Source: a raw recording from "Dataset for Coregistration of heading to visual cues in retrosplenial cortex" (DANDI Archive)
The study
The authors ask how mouse retrosplenial cortex aligns the sense of heading with visual landmarks. Awake head-fixed mice walk in an air-floated circular chamber with cues on its wall; a motor turns the chamber, so heading relative to the cues changes while the head stays still.

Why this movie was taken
It is one of many recordings across mice and cue arrangements, not chosen for what it shows. This session is one in which wall cues were swapped between recordings; lighting during the clip is not recorded. Male mouse SKKS088 (TITL-GCaMP6s, Slc17a7-Cre); excitatory cell bodies and neuropil express GCaMP6s, brighter when a neuron fires. One grey two-photon fluorescence panel, 2.18 µm per pixel (about 830 µm across). 180 frames, 0.3 s apart, 0 to 53.7 s, each the average of 3 raw frames; pixels binned 2x2, slight smoothing, fixed contrast, no motion or bleaching correction. It is an excerpt (raw frames 4959-5498 of 7550); brief events are blurred. Chamber still 0 to 3.8 s, then turning at about 21 degrees/s from 3.9 s to the end; starting heading (-139 degrees) regained at 21.4 and 38.9 s.

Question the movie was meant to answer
Does fluorescence of cells or neuropil vary with chamber movement or heading, and if so where and when?

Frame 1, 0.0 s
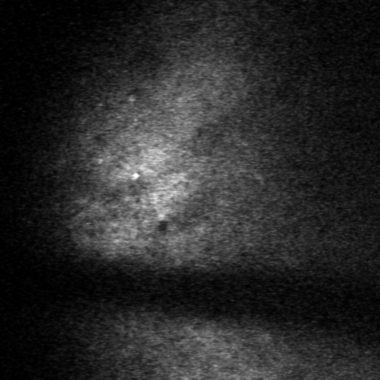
Excitatory neurons of the mouse retrosplenial cortex fill this field, their cell bodies set in neuropil, the dense mesh of dendrites and axons. GCaMP6s binds the calcium that enters when a neuron spikes, so brightness reports recent firing, lagging and outlasting it by up to a second or more. From other work, this cortex receives heading signals from the anterior thalamus and visual input from visual areas, and some of its neurons fire only at particular headings. Turning the walls around a fixed head moves the landmarks without the head rotation that normally drives the vestibular sense, so a response to heading here would lean on vision, perhaps helped by the mouse's own stepping.

At this moment the chamber is still, and the cortex shows a diffuse neuropil glow with few distinct cells. One compact spot, about the size of a cell body, stands out and is probably a neuron that is active or has high resting calcium; a single frame cannot say which. The broad dark band is probably a large surface vessel, perhaps the midline sinus between the hemispheres, whose blood absorbs light; the small dark hole is probably a vessel running downward. The uneven glow across the tissue probably reflects expression, depth and illumination as much as activity.

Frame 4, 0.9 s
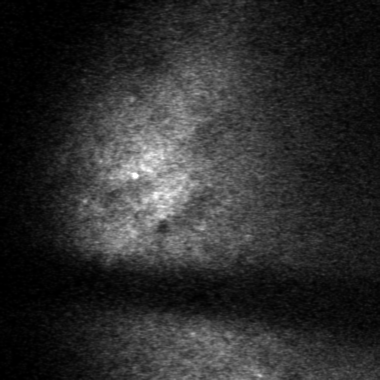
With the chamber still, the cortex's diffuse glow begins to climb: the neuropil brightens by about 11% between 0.3 and 0.9 s, several times the flicker between neighbouring frames, while keeping its pattern. That fits a modest, widespread rise in activity, perhaps with arousal or stepping, although a small change of focus or signal gain cannot be excluded over so short a time. The compact bright neuron (or neuron-like spot) persists throughout, dimming slightly at 0.3 s and recovering. Such steadiness fits sustained firing, high resting calcium or strong expression better than a single short burst, although GCaMP6s decays slowly enough that 0.9 s cannot settle it.

One candidate event lies in the tissue across the dark band, where a small spot near the field edge becomes visible at 0.6 s and remains at 0.9 s. It is probably a cell body or process whose calcium rose with spontaneous firing, but slight brain motion could also have brought it into focus. Because the landmarks have not moved, neither change can be a response to chamber rotation; stepping, arousal or the current heading could still drive them.

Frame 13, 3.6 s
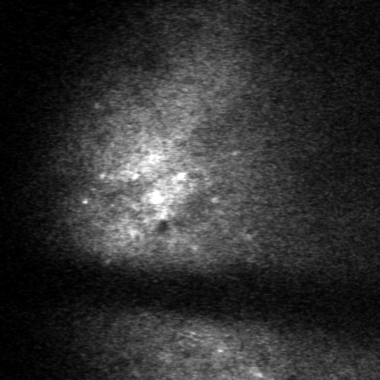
The whole visible cortex swells in brightness twice while the landmarks are still stationary, so this activity cannot be a response to chamber rotation. The neuropil rises to about 12% above its median by 1.5 s, falls back by 2.1 to 2.4 s and climbs again to about 14% at 3.6 s. The rise reaches 20% in the brightest tissue but only about 7% across the dark band, and this unevenness argues against a simple change of gain. A surge of arousal or stepping is a likely cause, but neither is shown.

A patch just beside the small vessel brightens sharply at 1.2 s and stays brighter than its surroundings through 3.6 s; its dip near 2.4 s mirrors the neuropil around it, so it probably reports sustained firing rather than two bursts. The patch is wider than one soma and looks double at 1.8 s, so it probably holds neighbouring cells.

From 2.7 s other cell-sized spots appear, one beyond the vessel and one across the dark band; by 3.6 s more have joined on the near side. The vessel keeps its position, which argues against sideways brain motion, though a small focus shift remains possible.

The steady compact neuron stands out less at 3.0 and 3.6 s mainly because the tissue around it has brightened; its own signal has hardly changed.

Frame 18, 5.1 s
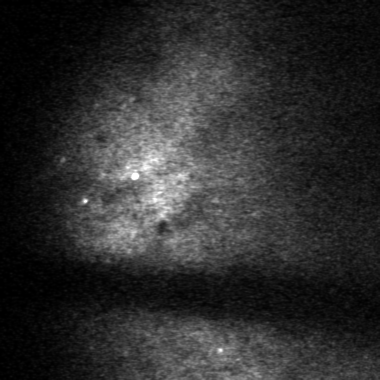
Activity shifts from one set of excitatory neurons to another as the chamber begins turning, while the field-wide neuropil swell subsides from about 14% above its median at 3.9 s to about 4% at 5.1 s. The patch beside the small vessel and a cell body near it fade over the same second, at a pace that fits calcium clearing and GCaMP6s unbinding once firing slows. The spot near the field edge across the dark band fades too. Meanwhile the compact neuron that has been bright from the outset, roughly 70 µm from the patch, brightens further at 4.5 s and stays intense at 5.1 s, probably a renewed burst on top of ongoing firing. A second neuron at the lateral edge of the tissue, already rising since about 3 s, reaches its peak by 4.2 s and holds.

The opposite changes in close neighbours, with the vessel in place, show that the field-wide dimming is not the whole story. The compact neuron's rise begins about 0.6 s into rotation, when the walls have turned only 10 to 15 degrees, so motion onset, the new heading, stepping or coincidence could each explain it. Heading tuning predicts strong activity there again near 22 and 39.5 s. The fading patch and the neuropil were active before rotation, so their decline need not be caused by it.

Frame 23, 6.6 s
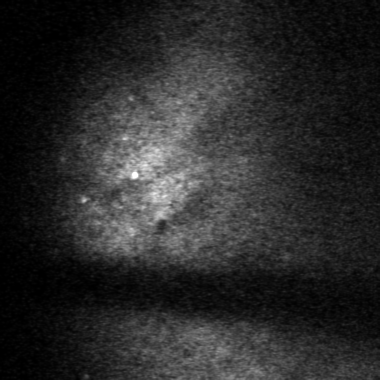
One excitatory neuron keeps its calcium high as the landmarks sweep past, while several others fall back. The neuron that rose steeply at 4.5 s is still intense at 6.6 s, when the walls have turned about 55 degrees. It is probably still firing, but GCaMP6s decays slowly and the spot looks clipped at this contrast, so a decline could be hidden. A heading field tens of degrees wide would fit, as would a response to motion or stepping; only the later revolutions can separate these.

The neuron across the dark band stays bright to 5.4 s, drops by 5.7 s and is barely distinct by 6.6 s. The second neuron on the near side also dims. A weaker cell-sized spot farther from the band shows from 5.4 to 6.0 s and then fades, and another emerges by 6.3 to 6.6 s.

The drop across the band is abrupt for GCaMP6s clearance, and small vessel shadows change shape or vanish, so slight focus shifts probably contribute. The neuropil dims slightly by 6.6 s, without a clear rotation-locked response.

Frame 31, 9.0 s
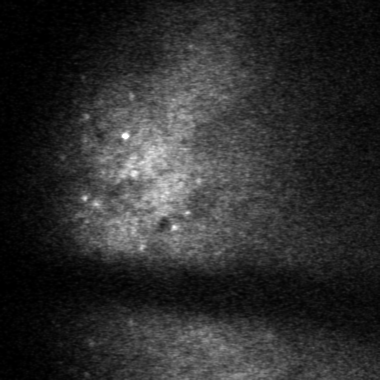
Activity passes from one excitatory neuron to another as the landmarks keep turning. The neuron that brightened at 4.5 s stays bright to about 7.5 s, then falls to a weak spot by 8.7 s, consistent with firing slowing or stopping and GCaMP6s decaying. About 85 µm away, a neuron that first brightened at 6.9 s and weakened by 7.8 s surges by 8.7 s, probably firing a second, stronger burst.

A cell-sized spot beside the small vessel emerges from 7.5 to 7.8 s and persists. A second cell, about 40 µm from it and just beyond the vessel, had been silent and lights up from 8.4 s, when the walls have turned about 90 degrees. Several fainter spots have joined by 9.0 s, while the neuron at the lateral edge of the bright tissue peaks near 7.5 to 8.1 s and dims. Staggered timing and opposite changes argue against focus drift as the sole cause, although the vessel's changing outline means it may contribute.

The walls have now turned about 105 degrees. This sequence could reflect different heading preferences, stepping or arousal; heading tuning predicts the return of both the surging neuron and the cell beyond the vessel near 26 s. The neuropil shows no comparable change.

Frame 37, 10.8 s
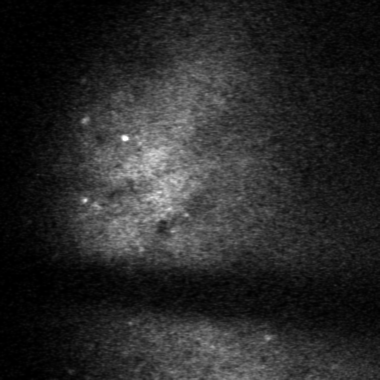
One excitatory neuron holds high calcium while several companions fall quiet. The neuron that surged by 8.7 s is still intense at 10.8 s, as the walls go from about 100 to 145 degrees of turn. Continued firing is likely, although slow GCaMP6s decay and clipping could hide a decline.

The cell-sized spot beside the small vessel fades from 9.3 s and is nearly gone by 10.2 s, while the cell just beyond the vessel peaks near 9.6 s, at about 115 degrees of turn, and declines more slowly. The remnant of the neuron bright from 4.5 s sinks into the neuropil. A neuron near the lateral edge of the tissue brightens by 9.6 s, then partly dims. Across the dark band, another becomes distinct by 10.5 s and persists.

Vessel and cells shift together by about 5 µm, so a small brain movement, perhaps with focus change, may account for some faint losses, but not for the opposite changes. Heading tuning predicts that the sustained neuron will be bright again from about 26 to 28 s, and the one across the band near 28 s. The neuropil dims by about a tenth between 9.0 and 10.8 s; a single passage cannot tie this to heading.

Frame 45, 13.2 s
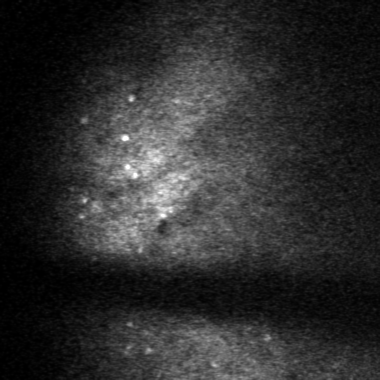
A new group of excitatory neurons joins in, after a quiet stretch, while the neuron that surged by 8.7 s stays bright. Two neighbours about 65 to 85 µm from it are not distinct at 12.0 s. The farther is bright by 12.3 s and the nearer only faint, but by 12.9 s both are bright, probably from staggered bursts. A cell farther from the dark band goes from faint at 12.9 s to bright at 13.2 s, as a spot beside the small vessel strengthens. Small spots also emerge across the band, while the neuron already distinct there peaks near 12.0 to 12.3 s and dims.

The vessel looks sharper by 12.3 s, so refocusing may contribute, but the staggered, opposite changes favour activity. The walls have turned 175 to 195 degrees; tuning predicts the pair's return near 30 s, though stepping or arousal could also recruit many cells together. The sustained neuron's signal now spans nearly 100 degrees, making narrow heading tuning less likely. The neuropil shows no clear response.

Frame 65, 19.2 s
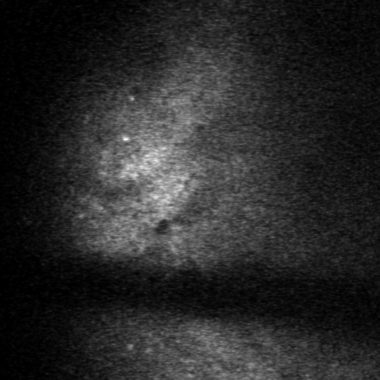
The retrosplenial population moves from broad to sparse activity as the walls turn from about 190 to 315 degrees. The neighbouring pair fades unevenly from 14.1 s and has sunk into the neuropil by 19.2 s, while the spot beside the small vessel is lost by 16 to 17 s. These declines last seconds, so tapering firing is more likely than one burst clearing. A cell close to the dark band peaks at 14.1 s and is gone by 17.1 s; across the band, two neighbours are clearest at 17.1 s, then dim. Heading tuning predicts their returns near 31.6 and 34.6 s.

The long-sustained neuron weakens at 15.3 to 16.2 s, recovers by 17.1 to 18.3 s, then shrinks. This second rise, within one revolution, suggests repeated bursts and further weakens a single narrow heading field. By 19.2 s new vessel-like shadows appear near the band, so a focus shift probably exaggerates the late fading. The neuropil shows no clear response.

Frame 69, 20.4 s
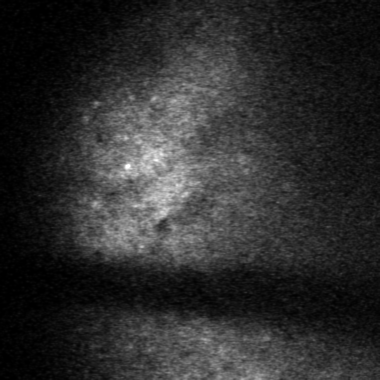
The long-sustained deep neuron finally loses its calcium signal as a neighbour becomes active. It dims by 19.5 s and drops by half at 19.8 s, fast for GCaMP6s decay, so a slight focus change may sharpen the step. Yet it does not recover at 20.4 s, when other cells are again distinct, so its firing probably ended. The small spots across the dark band also weaken, and fine texture softens for a frame or two at 19.8 to 20.1 s, but the active cells as a group lose little signal. Stepping often shifts the brain in head-fixed mice, but stepping is not shown here.

The neighbour, about 65 µm away at the place of the nearer member of the pair seen from 12.3 s, is modest at 19.5 s and faint at 19.8 to 20.1 s, then intense at 20.4 s, while its partner stays quiet. Refocusing may contribute to its jump. Another cell nearer the lateral edge is modestly bright at 20.1 s and persists.

The walls have turned about 315 to 340 degrees; heading tuning predicts the newly bright neuron's return near 38 s. The neuropil shows no clear response.

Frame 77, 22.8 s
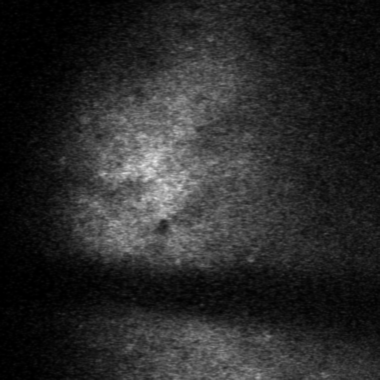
The retrosplenial population stays sparse as the walls pass their starting heading at 21.4 s and go about 30 degrees beyond it. The neuron intense at 20.4 s holds through 20.7 s, weakens by 21.3 s and blurs into the neuropil at 21.6 s. It partly returns at 21.9 to 22.5 s and is lost again at 22.8 s. Small cells near the lateral edge also weaken at 21.6 s, partly return and are mostly lost by 22.8 s, so shared focus shifts probably explain those dips; waning firing may explain the slower decline.

Two cell-sized spots beside the dark band become clearer by 21.9 s, when the lateral cells are also visible, and remain faintly visible at 22.8 s. They may be newly active or refocused neurons. Across the band, the neuron first seen there at 10.5 s brightens again at 20.7 s, holds to about 22.2 s, from roughly 15 degrees before the starting heading to 15 degrees past it, and then drops.

The neuron that brightened at 4.5 s is at its baseline near 22 s, the return predicted by a simple heading field. This weakens heading tuning for that cell, though a late return or loss of focus remains possible. The neuropil shows no clear response.

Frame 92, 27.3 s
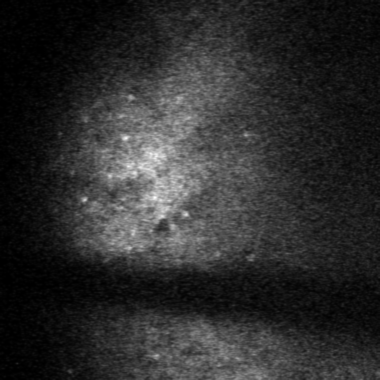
The retrosplenial population goes from sparse activity to a staggered recruitment as the walls move from about 30 to 120 degrees into their second turn. A neuron at the lateral edge climbs unsteadily from about 24.0 s, is intense at 25.8 s and declines only slowly, still well above its baseline at 27.3 s. That fits a series of spikes building to a peak and then tapering. A neighbour about 75 µm away, modest from 24.3 s, peaks with it and fades. The cell just beyond the small vessel, silent since its first-turn burst, returns from 25.5 s and is bright from 26.1 to 27.3 s, at about 85 to 120 degrees, nearly the same headings as at 8.4 to 9.6 s. A cell deeper in the tissue follows by 26.7 to 27.3 s, at the place of the neuron that surged by 8.7 s.

A second vessel shadow sharpens by 25.8 s, so refocusing probably helps reveal faint cells, but it cannot easily explain these opposite changes.

The lateral-edge neuron is the one that peaked at 4.2 and 7.5 s, about 165 µm from the neuron predicted back near 26 s, so its peak says nothing about that prediction. Two cells now return close to their first-turn headings, which supports heading tuning for them. The neuropil shows no clear response.

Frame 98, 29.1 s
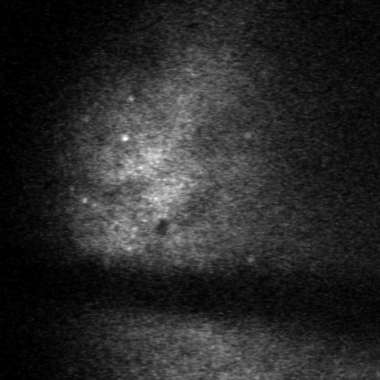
One excitatory neuron deep in the near-side tissue, about 200 µm from the small vessel, enters a strong burst as its neighbours quiet. It is modest at 27.3 s, intense by 27.6 s and peaks near 27.9 s, then holds with a slight decline to 29.1 s. Continued or tapering firing would fit, but so would slow GCaMP6s decay. A cell close to the dark band brightens at 27.6 s and fades by 28.5 s, probably a shorter burst.

The cell just beyond the small vessel weakens at 27.6 s and fades over the next two seconds, as on the first turn, when it also declined after about 120 degrees. The adjacent vessel shadow disappears by 28.2 s, so a focus shift may contribute, though it cannot easily explain one soma brightening so strongly.

The walls go from about 120 to 160 degrees into this turn. The deep burst comes at the same place as the neuron that surged by 8.7 s and within its predicted return of 26 to 28 s, though it peaks some 20 to 30 degrees later than that surge. Across the band, no distinct cell appears near 28 s, weakening that prediction unless focus hides it. The neuropil shows no clear response.

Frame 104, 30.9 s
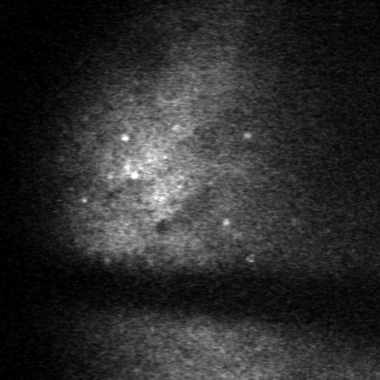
Several excitatory neurons join the one that began its burst at 27.6 s, which stays bright throughout. About 115 µm from it, a cell brightens stepwise from 29.7 s, peaks at 30.6 s and drops at 30.9 s. A cell on the far side of the small vessel strengthens from 30.3 to 30.9 s. The largest change is at 30.9 s, when two neighbours about 65 and 85 µm from the sustained neuron light up, the farther much more strongly.

The peaking cell's drop within 0.3 s is fast for GCaMP6s decay, and a vessel shadow sharpens beside the small vessel, so a focus shift probably contributes. A neuron beside the dark band now shows a ring, as expected when GCaMP6s is excluded from the nucleus of a well-focused soma.

The neighbours' spacing, and the farther leading, resemble the pair of 12.3 s, predicted back near 30 s. At about 195 degrees into this turn they are roughly a second late. This modestly supports heading tuning, and suggests the sustained neuron may be the one that surged by 8.7 s, but one repeat is weak evidence. The neuropil shows no clear response.

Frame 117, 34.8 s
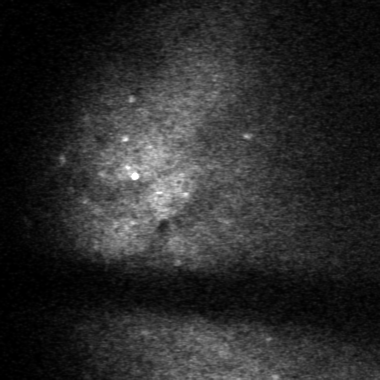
The farther neuron of the pair enters its strongest sustained state, while activity around it turns over. It intensifies by 31.5 s and stays near clipping through 34.8 s, probably with continued firing; its nearer partner persists more weakly. A third neighbour brightens at 31.5 to 32.1 s, then sinks into the neuropil. The deep neuron that had been bursting since 27.6 s wanes from about 33.9 s, probably as its firing tapers. About 85 µm beyond it, and 170 µm from the pair, another cell emerges by 33.0 s, is bright from 33.3 to 34.5 s and then dims, resembling a burst and decay. Shadows near the vessel change, so defocus may contribute to the late dimming.

The cells beyond the vessel and beside the dark band fade by 33 to 34 s. Across the band, spots emerge by 33.6 to 34.8 s, but not at the places of the two neighbours predicted back near 34.6 s, which stay at baseline. This weakens heading tuning for those two.

The walls have turned about 275 degrees into this revolution. On the first turn the pair was already fading here, so its similar onset supports heading tuning, but its differing duration suggests behaviour or arousal also matters. The neuropil shows no clear rotation-locked response.

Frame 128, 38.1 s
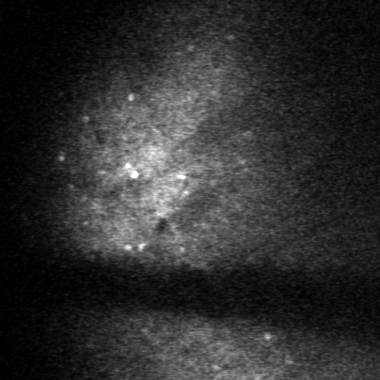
The farther neuron of the pair keeps its calcium high while its neighbours take turns. It stays near clipping from 34.8 to 38.1 s, when its partner, about 25 µm away, disappears by 35.4 s, is faint at 37.5 s and bright again at 37.8 to 38.1 s. About 105 µm away, another cell is bright at 36.0 to 36.6 s, dimmer at 36.9 s, lost at 37.5 s and back at 38.1 s. The brain shifts by about 3 µm at 37.5 s and several cells dip together, so that brief loss and return probably owes much to focus. A cell beyond the vessel peaks at 36.0 s and fades.

Beside the dark band, one neuron appears by 37.5 s and a second about 30 µm away by 38.1 s; they lie some 80 µm or more from the two spots of 21.9 s, so they are different cells. Across the band, the neuron that was bright at 20.7 to 22.2 s brightens again from 37.5 s, at a slightly earlier heading.

The partner's return comes at the same place and nearly the same heading, about 340 degrees, as the neuron that became intense at 20.4 s, so the return predicted near 38 s is met. The farther neuron's signal spans roughly 140 degrees (205 to 345), which argues against narrow heading tuning. The neuropil shows no clear response.

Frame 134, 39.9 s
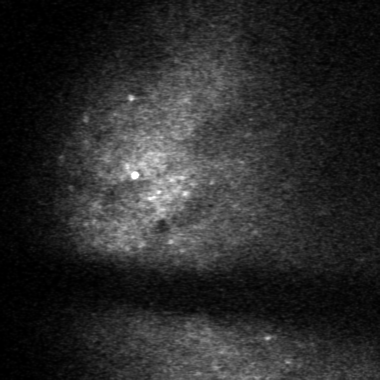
Activity shifts within a small patch of retrosplenial cortex as the walls pass their starting heading for the second time, at 38.9 s. The farther neuron of the pair stays near clipping, while its partner remains visible to 39.6 s and is fainter at 39.9 s. The cell about 105 µm away fades gradually from 38.1 s, as expected when firing tapers. Between these cells and the small vessel, several small spots emerge from 39.0 s and persist, as one beyond them strengthens; they may be newly active somata or processes.

The two neurons beside the dark band dim by 39.0 s, as does a cell at the lateral edge, so a focus shift may contribute. Across the band, the neuron that was bright around the previous passage of this heading, at 20.7 to 22.2 s, is bright again throughout this interval. That modestly supports heading tuning, although it was also bright at other headings on the first turn.

The neuron that brightened at 4.5 s is the pair's farther member, already near its ceiling, so this passage cannot test the rise predicted near 39.5 s; its silence at the same heading near 22 s still argues against a simple field there. Its sustained signal now spans about 175 degrees, further evidence against narrow tuning. The neuropil shows no clear response.

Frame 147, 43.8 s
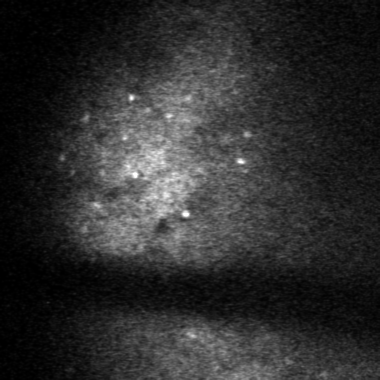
A neuron just beyond the small vessel fires at the same heading for the third time, while the long-sustained neuron finally lets its calcium fall. The vessel cell starts at 42.9 s and is intense by 43.8 s, with the walls 85 to 105 degrees into this turn. It lies where a cell lit up from 8.4 s and from 25.5 s, at about 90 and 85 degrees, and it was quiet between. This precise return is the clearest sign of heading tuning so far.

The long-sustained neuron stays near clipping through 42.0 s, then shrinks and dims to 43.8 s, probably as firing tapers. Its strong signal spanned roughly 230 degrees of turn, too broad for narrow heading tuning. The deep neuron that burst at 27.6 s shows only a weak, brief rise near 43.5 s.

The small spots near the vessel, visible at 39.9 s, are mostly lost by 40.5 s, so refocusing probably contributed to them. Two neurons about 60 µm apart, toward the dim side away from the sustained cell, are distinct by 41.1 s; one strengthens by 42.0 s and stays bright.

A lateral-edge cell is clearest at 42.3 to 43.2 s, but it lies about 105 µm from the lateral-edge neuron that peaked near these headings on both earlier turns. That neuron stays quiet now, which weakens heading tuning for it. The neuropil shows no clear response.

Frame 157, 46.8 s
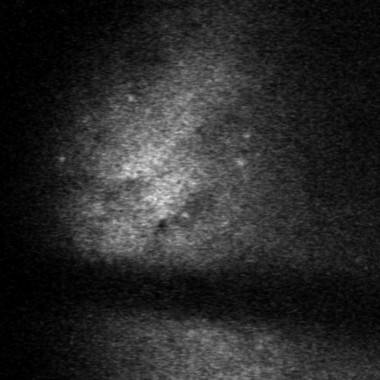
The retrosplenial population falls from scattered bursts to near quiet as the walls go from about 100 to 165 degrees into the third turn. The neuron just beyond the small vessel stays intense through about 45.3 s, peaking near 115 degrees, then shrinks and is faint at 46.8 s, a seconds-long decline that fits firing ending and GCaMP6s decaying. Deeper in the tissue, the long-sustained neuron fades from 44.7 s as its partner, about 25 µm away, shows briefly; both have merged into the neuropil by 46.2 s. The spot across the band is also lost. A lateral-edge cell strengthens near 46.2 s, so the decline is not uniform, though softer tissue texture at 46.8 s suggests defocus adds to it.

The vessel cell has now risen, peaked and faded over nearly the same headings on all three turns, starting at 85 to 92 degrees, peaking near 100 to 120 and spent by about 180, with only its strength differing. Such a repeat is hard to explain by focus or chance stepping, so heading, or the landmarks seen there, probably drives it. The deep neuron, which burst at 27.6 s, rose only weakly near 43.5 to 44.1 s and stays quiet at 45.1 s, which weakens tuning there. The neuropil dims by several percent near 46 s without a clear response.

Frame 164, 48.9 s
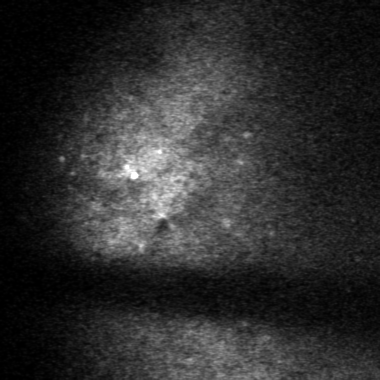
The neighbouring pair becomes active again at nearly the same heading as on both earlier turns. Through 48.0 s this deep tissue holds no distinct cells; its glow strengthens slightly at 48.3 s, and at 48.6 s two somata about 25 µm apart light up, with a third about 75 µm away. By 48.9 s one of the pair is near clipping, probably a strong burst still building. The spacing and position match the same pair.

The walls are then about 200 degrees into this turn, against roughly 175 to 195 at the earlier onsets. A third return supports some heading dependence of the pair's onset, but less strongly than the cell beyond the vessel, because the farther neuron was also bright at many other headings and its duration has varied widely. Three cells appearing together as the vessel shadow changes shape suggests that refocusing contributes, but it cannot easily explain the continued strengthening.

On the dimmer side, the farther of two neurons from the band strengthens by 48.3 s and fades by 48.9 s, so recruitment is not uniform. The neuropil shows no clear response.

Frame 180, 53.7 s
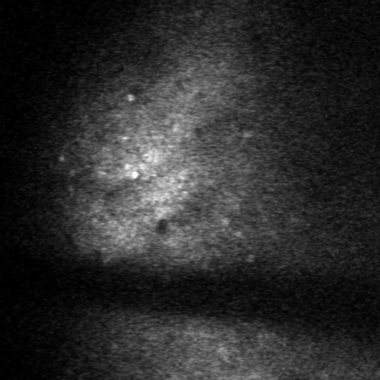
The neuron that led the pair's third return keeps its calcium high for several seconds, then begins to wane. It stays near clipping through 51.3 s, and by 53.7 s is slightly smaller but still bright, probably as firing tapers. Its partner persists more weakly, while the third cell of 48.6 s is gone by 49.8 s. About 135 µm from the pair, another neuron shows from 51.3 to 52.8 s and fades; toward the dim side, several small cells are clearest near 52.2 s and then weaken. A cell about 170 µm from the pair, quiet since about 48 s, becomes bright at 53.4 to 53.7 s; it had been active through much of the movie. The vessel's changing outline leaves room for some focus effect.

The walls are now about 275 degrees into this turn. Across three turns the pair's onset recurs near 170 to 200 degrees, but its duration varies severalfold, so heading may help trigger firing while behaviour or arousal helps sustain it. Three passes without tracking of stepping cannot settle this. The neuropil shows no clear response to movement or heading.

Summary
Excitatory retrosplenial neurons fire in bursts, and GCaMP6s reports the calcium that enters with spikes. While the chamber was still, scattered neurons were active and the neuropil swelled twice, by 1.5 s and again from 3.0 to 3.9 s. The second swell reached about 14% above the median on the near side, 20% in the brightest tissue and 7% across the dark band, and it subsided by 6 s as rotation began. As the walls turned, activity passed among small groups, sparse around 22 to 24 s and 46 to 48 s.

Fixed positions identify recurring cells. The neuron bright at 0.0 s, the one that brightened at 4.5 s and the pair's farther member are one cell, bright again from 12.3 s, from 30.9 to about 43 s, and from 48.6 s to the end. The pair's nearer member, about 25 µm away, is the cell that became intense at 20.4 s. The deep neuron that surged by 8.7 s is the one that burst at 27.6 s. A cell just beyond the small vessel fired from 8.4, 25.5 and 42.9 s. Brief dips shared by many cells, near 23, 41 and 47 s, suggest occasional focus shifts.

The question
This movie answers partly. Single cells clearly varied, and at least one varied with heading. The cell beyond the vessel switched on at 85 to 92 degrees of turn on all three revolutions, peaked near 100 to 120 and was otherwise almost silent; its profile correlated at 0.94 to 0.98 between turns. It was picked as the most consistent of 60 sites, most of which showed no reliable repeat. In freely moving mice only about 12% of retrosplenial units passed as head-direction cells (PMC10932540).

The pair's onset also recurs, near 170 to 200 degrees, but its farther member was bright at many other headings. The deep neuron surged near 100 and 125 degrees on two turns, with only a weak third rise. A lateral-edge neuron that peaked near 75 to 90 degrees on two turns was quiet on the third.

The largest neuropil change came before movement, so rotation did not cause it. A dip of several percent near 135 to 175 degrees appeared on each turn, but it is barely above chance. Few revolutions and unmeasured stepping prevent a firm conclusion about the population.

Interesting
1. The cell beyond the vessel repeats its heading field while its strength roughly doubles on the third turn. Heading or a landmark view may set when it fires, and arousal or stepping how strongly. The repeat is clear, the cause a guess. Swapped or darkened cues, with more rotations, would separate heading from view.

2. The pair's farther neuron stays bright for about 4.5 to 13 s after similar onset headings, and its partner fires at other times without it. Heading may bias onset while arousal, stepping or recurrent input sustains firing. Pupil and step tracking over the full recording would test this.

3. Neuropil and somata swell together before the chamber moves. Arousal or stepping is a likely cause, since the unevenness argues against a gain change, but neither was recorded. In another session of this mouse a larger rise followed rotation onset instead. Aligning neuropil to movement of the animal and of the chamber would tell.

